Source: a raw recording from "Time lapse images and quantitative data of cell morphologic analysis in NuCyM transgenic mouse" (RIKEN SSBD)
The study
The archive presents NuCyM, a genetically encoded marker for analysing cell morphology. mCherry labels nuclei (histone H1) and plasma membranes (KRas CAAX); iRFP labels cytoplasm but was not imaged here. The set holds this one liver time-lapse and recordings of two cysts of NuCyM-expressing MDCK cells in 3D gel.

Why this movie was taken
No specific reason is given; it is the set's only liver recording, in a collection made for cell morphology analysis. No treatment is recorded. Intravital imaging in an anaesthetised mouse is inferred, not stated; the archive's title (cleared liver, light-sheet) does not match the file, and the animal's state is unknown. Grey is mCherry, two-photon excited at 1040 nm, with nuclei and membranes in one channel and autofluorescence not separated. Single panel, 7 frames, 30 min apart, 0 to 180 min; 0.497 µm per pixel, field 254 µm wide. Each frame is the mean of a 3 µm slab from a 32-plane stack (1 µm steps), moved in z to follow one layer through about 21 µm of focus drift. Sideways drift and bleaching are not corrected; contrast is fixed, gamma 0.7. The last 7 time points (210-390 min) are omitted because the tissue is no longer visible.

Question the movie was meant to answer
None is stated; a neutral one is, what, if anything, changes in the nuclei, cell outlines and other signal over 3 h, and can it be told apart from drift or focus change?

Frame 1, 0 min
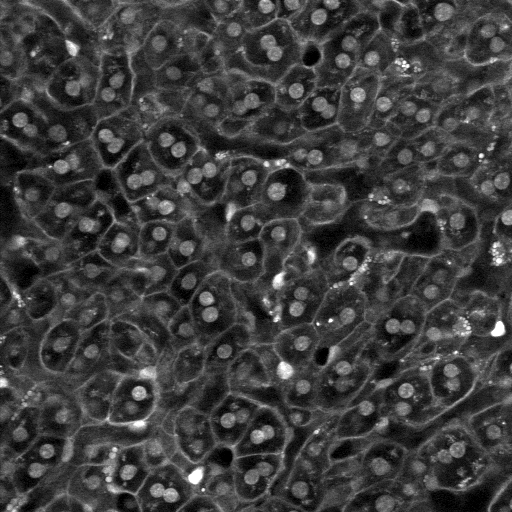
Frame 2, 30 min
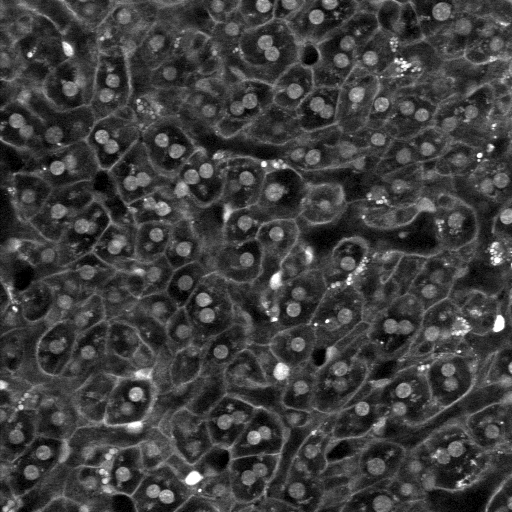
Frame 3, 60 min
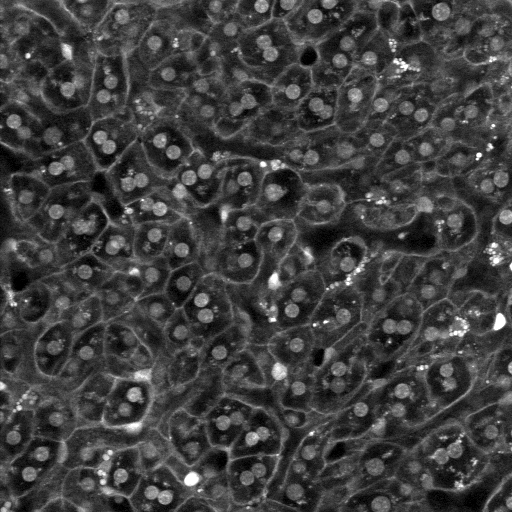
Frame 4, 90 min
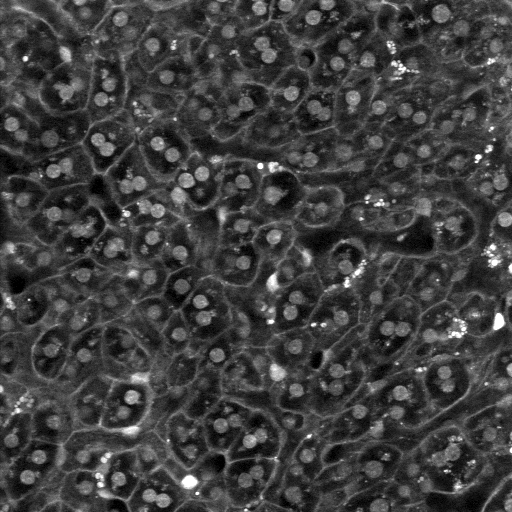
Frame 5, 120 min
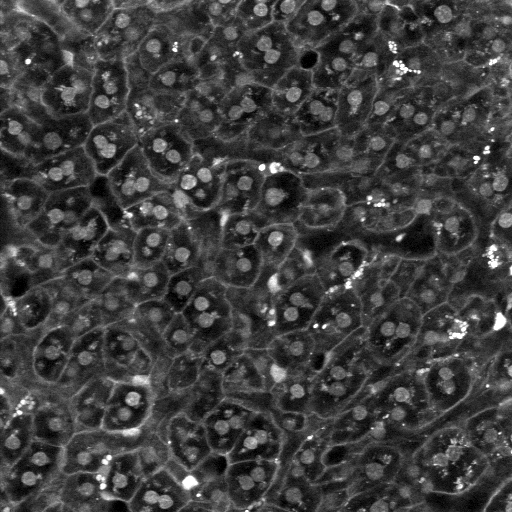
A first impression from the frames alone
Bead-bearing cells brighten progressively in place while hepatocyte nuclei do not. Frames: the clusters keep their positions and brighten from the first interval. Many saturate by 150-180 min. The notes give a median rise of at least 1.7-fold while nuclei fall by about a tenth, so neither a uniform gain in signal nor simple refocusing explains it. Established: stellate-cell droplets hold retinoids, but their classic autofluorescence is excited at short wavelengths and fades quickly; lysosomes and lipofuscin fluoresce broadly, and mCherry resists lysosomal degradation. Inference: beads in probable stellate or Kupffer cells may be gaining a laser-generated fluorescent product, oxidised lipid or retinoid, or reporter protein taken up into lysosomes. The signal moves opposite to bleaching, which makes it the strongest unexplained trend.

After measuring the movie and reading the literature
Droplet clusters in liver brighten during laser imaging
During three hours of repeated laser imaging of one mouse liver, 15 of 16 clusters of tiny droplets became brighter relative to nearby nuclei, as imaging-induced fluorescence would do, though the cause was not tested.

First, what could not be tested. There is no unexposed field, no unlabelled mouse, no second movie, no spectrum and no access to the full stacks. The cause and the cell type are therefore inferred, and a contribution from averaging a 3 µm slab that was moved in z cannot be fully excluded.

What is seen is a selective brightening. Clusters of round beads lie beside dim nuclei along sinusoids and between hepatocytes. After alignment, 15 of 16 hand-placed clusters end brighter than they began, with a raw median of 1.5-fold. Relative to their nearest nuclei the median is 1.39 at 120 min and 1.94 at 180 min, again with 15 of 16 above one. Random areas stay at 1.03 and 1.06, although only 11 of 16 clusters pass the upper tenth of random areas at 180 min. Fitted single droplets about double by 120 min, whichever frame they are chosen in.

Several results limit this. Three clusters are about flat. In the last interval only seven of 16 rise in raw signal. Blind detection in the first frame, mixed with other structures, gave little or no rise. Nuclei dim on the right and brighten at upper left, and a shared step of about a tenth occurs at 150 min. Droplets also look wider with time, as they might on entering the slab. Against a focus cause, nuclear edges stay sharp and clusters across the field rise together.

The rise is not confined to the bead clusters. Spots outside them and outside nuclei increase from 112 to 287, at least as early as those inside, and growing granules can be seen in hepatocytes. My first size for that effect was biased by the membrane mask; with time-symmetric masks it ranges from 1.08 to 1.59-fold. No order between droplets and granules is claimed.

The best inference, at about 50%, is fluorescent product made by repeated scanning. Galli and colleagues described scan-dependent fluorescence beginning in lipid-rich tissue and sparing nuclei, in living mouse cortex and in liver sections, and later work treats such gain at 1030-1110 nm as a sign of phototoxicity. Tissue stress without a laser cause, and reporter entering lysosomes, remain open. The record says nothing on this and no source paper was found. It is best filed as a probable liver case of a known imaging effect. A fresh field imaged at 180 min beside an unlabelled littermate would decide it.

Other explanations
1. Projection, slab choice, focus or alignment (about 15% as main cause). The 3 µm mean, moved in z over 21 µm drift, could brighten a droplet that moves into the slab, and the growing droplet width fits that. Against: scattered clusters rise in 12-15 of 16 cases at every normalised step; nuclear edge sharpness 1.00-1.08; random areas stay at 1.03-1.06. Compact bright cells fall in 9/9 raw, but only 6/9 relative to nuclei (median 0.88), so they are a weak control. Needs the full stack.
2. Shared gain, power or scatter: about 8-13% at frame 6, not the main cause, since the normalised ratio is already 1.39 at 120 min.
3. Tissue stress, ischaemia or lysosomal autofluorescence without a laser cause (about 20%). For: animal state unknown; granules outside clusters also increase. Nothing here separates it from rival-free laser damage.
4. mCherry reporter entering endosomes or lysosomes (about 15%). For: perinuclear granules; hypoxia removes polybasic proteins from the plasma membrane in another system. Against: local-peak membrane signal 0.94-1.06 of start, though this maximum can be inflated by granules, so it is weak evidence.
5. Ordinary retinoid autofluorescence: would be expected to fade (established knowledge); not tested.

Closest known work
PMC4208781 (Galli 2014; opened by passages) is nearest. Same: endogenous fluorescence rises with multiphoton scanning, starts in lipid-rich tissue, spares nuclei; in vivo in mouse cortex, and in mouse liver cryosections; lipid peroxidation proposed. Differs: picosecond label-free imaging; liver only as cryosections; no stellate-type droplets in the passages read. What is left as new: only the location, droplet clusters in labelled whole liver over 3 h, with cause untested.
PMC12407279 (opened by passages): hyper-fluorescence as a phototoxicity sign at 1030-1110 nm; chicken breast, triplet mechanism.
PMC6960139 (opened by passages): liver autofluorescence and stellate-cell vitamin A; no progressive rise in the passages read.
PMC9242647 (opened by passages): bears on rival 4 only.
PMC5974075 and PMC10939229 (opened): no matching liver result found.
PMC3174979, PMC9456374, PMC4128758: abstracts only, not opened.

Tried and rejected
- Blind detectors: mixed classes and depend on the frame chosen; results reported as evidence against.
- Hepatocyte granularity x2.9 in 98% of 122: withdrawn as mask-selection bias.
- Membrane loss of 31% at fixed pixels: not upheld by local-peak tracking.
- "Strongest in the droplets" and "droplets first": both withdrawn; no common measure supports either.
- Compact bright cells as a focus control: weaker than first stated after normalising.
- Granularity inside nuclei: poor noise control.
- Black-level sensitivity: only zero offset was computed, and an added constant would cancel in the background-subtracted integrals, so it tests nothing about clipping.
- Stellate versus Kupffer: undecided.

